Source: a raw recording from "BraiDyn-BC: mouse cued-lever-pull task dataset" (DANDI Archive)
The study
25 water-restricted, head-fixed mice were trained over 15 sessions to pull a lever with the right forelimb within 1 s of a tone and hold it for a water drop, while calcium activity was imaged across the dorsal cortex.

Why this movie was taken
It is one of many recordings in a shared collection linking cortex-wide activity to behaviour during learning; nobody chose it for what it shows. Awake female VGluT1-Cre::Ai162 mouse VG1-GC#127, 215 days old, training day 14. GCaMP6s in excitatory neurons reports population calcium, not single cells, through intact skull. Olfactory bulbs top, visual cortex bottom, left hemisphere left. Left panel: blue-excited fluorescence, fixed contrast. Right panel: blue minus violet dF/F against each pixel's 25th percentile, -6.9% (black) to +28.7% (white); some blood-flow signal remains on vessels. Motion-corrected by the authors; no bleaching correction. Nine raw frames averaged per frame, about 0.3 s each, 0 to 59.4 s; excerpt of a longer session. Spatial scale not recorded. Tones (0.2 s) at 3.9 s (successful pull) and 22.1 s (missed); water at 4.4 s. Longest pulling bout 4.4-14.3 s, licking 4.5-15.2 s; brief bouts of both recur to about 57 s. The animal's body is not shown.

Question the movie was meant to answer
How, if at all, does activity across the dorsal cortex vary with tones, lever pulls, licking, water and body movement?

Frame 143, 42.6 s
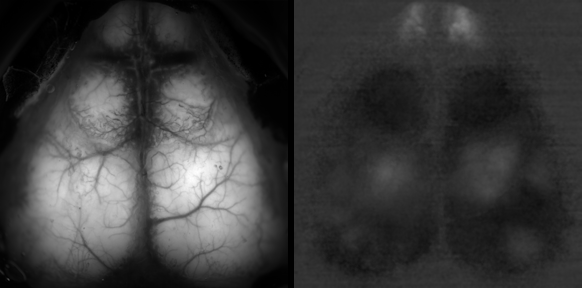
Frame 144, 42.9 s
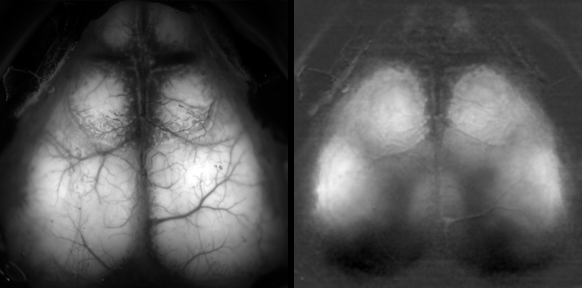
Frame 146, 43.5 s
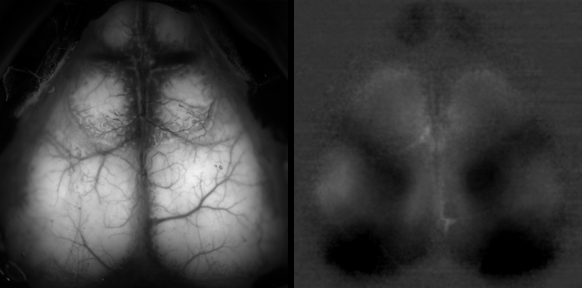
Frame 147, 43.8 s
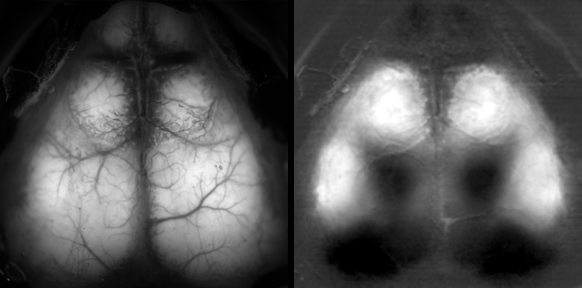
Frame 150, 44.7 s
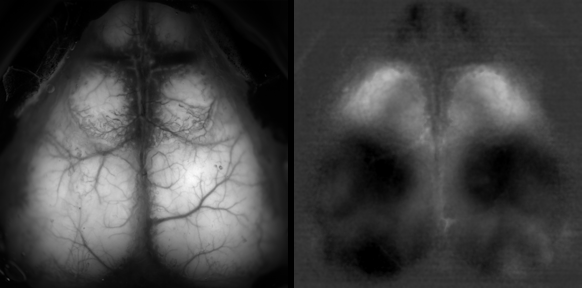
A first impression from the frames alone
Two near-identical synchronous bursts 0.9 s apart with no recorded tone, water, pull or lick. The bursts at 42.9 and 43.8 s each rise within one 0.3 s frame, are nearly bilateral, and recruit the same territories; the second saturates the frontal centres. The first is almost gone by 43.5 s. The same map appears with pulls or licks at 17.7, 26.1 and 34.2 s, so one stereotyped pattern occurs with and without recorded action. Established: some GCaMP6 lines show brief aberrant cortical events (PMC5604087). Whether this mouse does is unknown; unseen whisking, facial movement or a failed lick are rivals.

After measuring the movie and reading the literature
Two brief cortex flashes without any recorded action
Twice within a second, the same front-and-side areas on both halves of a mouse's brain flashed brightly for about half a second with no recorded pull, lick, tone or reward; the flashes are real and 10 of 15 like them in four task recordings came near a recorded action, but whether this pair reflects an unseen movement, a normal spontaneous pattern or an epilepsy-like discharge is untested.

The tests that would name the cause, face video, unaveraged traces and electrical recording, could not be run, and the one available test for a separate abnormal population came out against it. What follows is secure only as description.

While the mouse was neither pulling nor licking on record, both frontal motor areas and both lateral somatosensory territories lit up at 42.9 and 43.8 s. Frontal signal rose 22.3 and 23.9 points of dF/F, each within one 0.3 s frame, with half-widths of 0.46 and 0.74 s. The maps are nearly the same (r=0.946), though the second has deeper suppression of visual and medial somatosensory cortex. Raw blue fluorescence stepped 18-25% while visual cortex stayed flat, and the image moved at most 0.16 px. Averaging cannot have made the bursts, but it hides their onset order and true speed.

Matching bursts occur in 5 of 6 movies and 3 of 4 mice, 18 in all: three movies of this mouse, one of mouse 130, and resting mouse 73, but not mouse 116. In the four task movies 10 of 15 fell within 0.45 s of a pull or lick onset, against about 4 expected (p=0.0012). The coupling runs one way: 47 of 57 pull onsets had no such burst, and ordinary pulls and the rewarded pull gave different maps. The large burst at 40.2 s is also a different pattern. So this is not the usual pull response.

Could these be the epilepsy-like flashes known in some GCaMP lines? The nearest paper I opened, PMC5604087, describes anterolateral, bilateral flashes over 10%, about 0.5-1 s apart. Its test asks for a separate group of tall, narrow peaks. A gap appears among narrow peaks in mouse 127 (p=0.044), but it depends on a width cut chosen afterwards, disappears with all widths (p=0.906), and one population fits better. The rate, near 0.07 Hz, is below that paper's. With few peaks this is a weak negative. The source paper says its animals showed no such activity, citing an unavailable Fig. S2.

I judge a somatomotor motif with unseen movement most likely (about 50%, lowered because most pulls lack the burst), interictal-like events a serious rival (about 35%), and a movement-free motif less likely (about 13%). All three are inference. What is new is only a count of look-alike bursts in these few excerpts. Face video already in the dataset is the next test; LFP would settle the epileptiform question.

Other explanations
1. Interictal-like GCaMP-line events (about 35%, inferred). For: anterolateral, bilateral, over 10% dF/F, brief, 0.5-1 s spacing, as in PMC5604087; absent from most pulls; 12 narrow frontal peaks above 16 points in 3 min of mouse 127, near 0.07 Hz (two of these have other maps); some followed by undershoot. Large brief occipital or generalised flashes also occur: this clip 40.2 s, day 1 11.7 s, mouse 130 23.1 s. Against: the separate-cluster test came out against it. A gap among narrow peaks in mouse 127 (11.2 to 16.5 points, p=0.044) used a width cut chosen afterwards, vanished with all widths (p=0.906), and BIC preferred one component (141.4 vs 149.0); this clip alone p=0.289. Few peaks, so a weak negative. The rate is below the >0.1 Hz of that paper. Undershoot did not follow the second burst of the pair. No LFP. The authors deny such events.
2. Spontaneous motif with no movement (about 13%). For: 3 matching bursts in the resting mouse, without licks or pulls. Against: face and whiskers unseen there too.
3. Tone-evoked or startle response: excluded for this pair (nearest tone 22.1 s). Elsewhere, 1 of 6 missed tones in mouse 127 met a matching burst (day 11, 24.7 s) and one met an occipital flash (day 1, 11.7 s).
4. Illumination, motion or blood-flow artefact (under 2%): against it are the raw steps, flat visual cortex and sub-pixel shift; the 11-14% rise outside cortex is the one unexplained measurement.

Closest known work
PMC5604087 (Steinmetz 2017; opened) is the nearest. Same: brief, over 10% dF/F, bilateral, anterolateral flashes, 0.5-1 s refractory period, prominence-versus-width test. Different: mostly Emx1-Cre;Ai93, LFP-confirmed, distinct cluster; Slc17a7-Cre;Camk2a-tTA;Ai93 1/5 mice, Slc17a7-Cre;Ai95 0/7; Ai162 not in its incidence table. Left as new here: only a count of look-alike bursts in VGluT1-Cre::Ai162 mice, without LFP or a separable cluster, 10 of 15 near action.
PMC12307678 (source; opened): same animals, states no such events.
PMC9671502 (self-initiated lever pulls, widefield; search abstract only): cortical activity precedes pulls by seconds; relevant to the burst 1.2 s before the 45.0 s pull.
PMC12779545 (brain-wide movement encoding; abstract only): movement-related activity is widespread.
PMC6086366 (Daigle 2018) and PMC6608481 (somatomotor maps): tried, not in the open collection.

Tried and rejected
Illumination flicker, image motion, repeated frames, violet-subtraction artefact: rejected. Separate high-amplitude narrow cluster: not established. Uniqueness to this mouse: rejected. Burst as the usual pull response: rejected, 10 of 57 pull onsets. One map for all large bursts: rejected (40.2 s and day 1 12.0 s differ). Frontolateral site as the only one to flash: rejected, brief occipital flashes occur too, including in mouse 116. Face video, unaveraged frames and Fig. S2 could not be reached. PMC4608577 was opened by mistake and is unrelated.

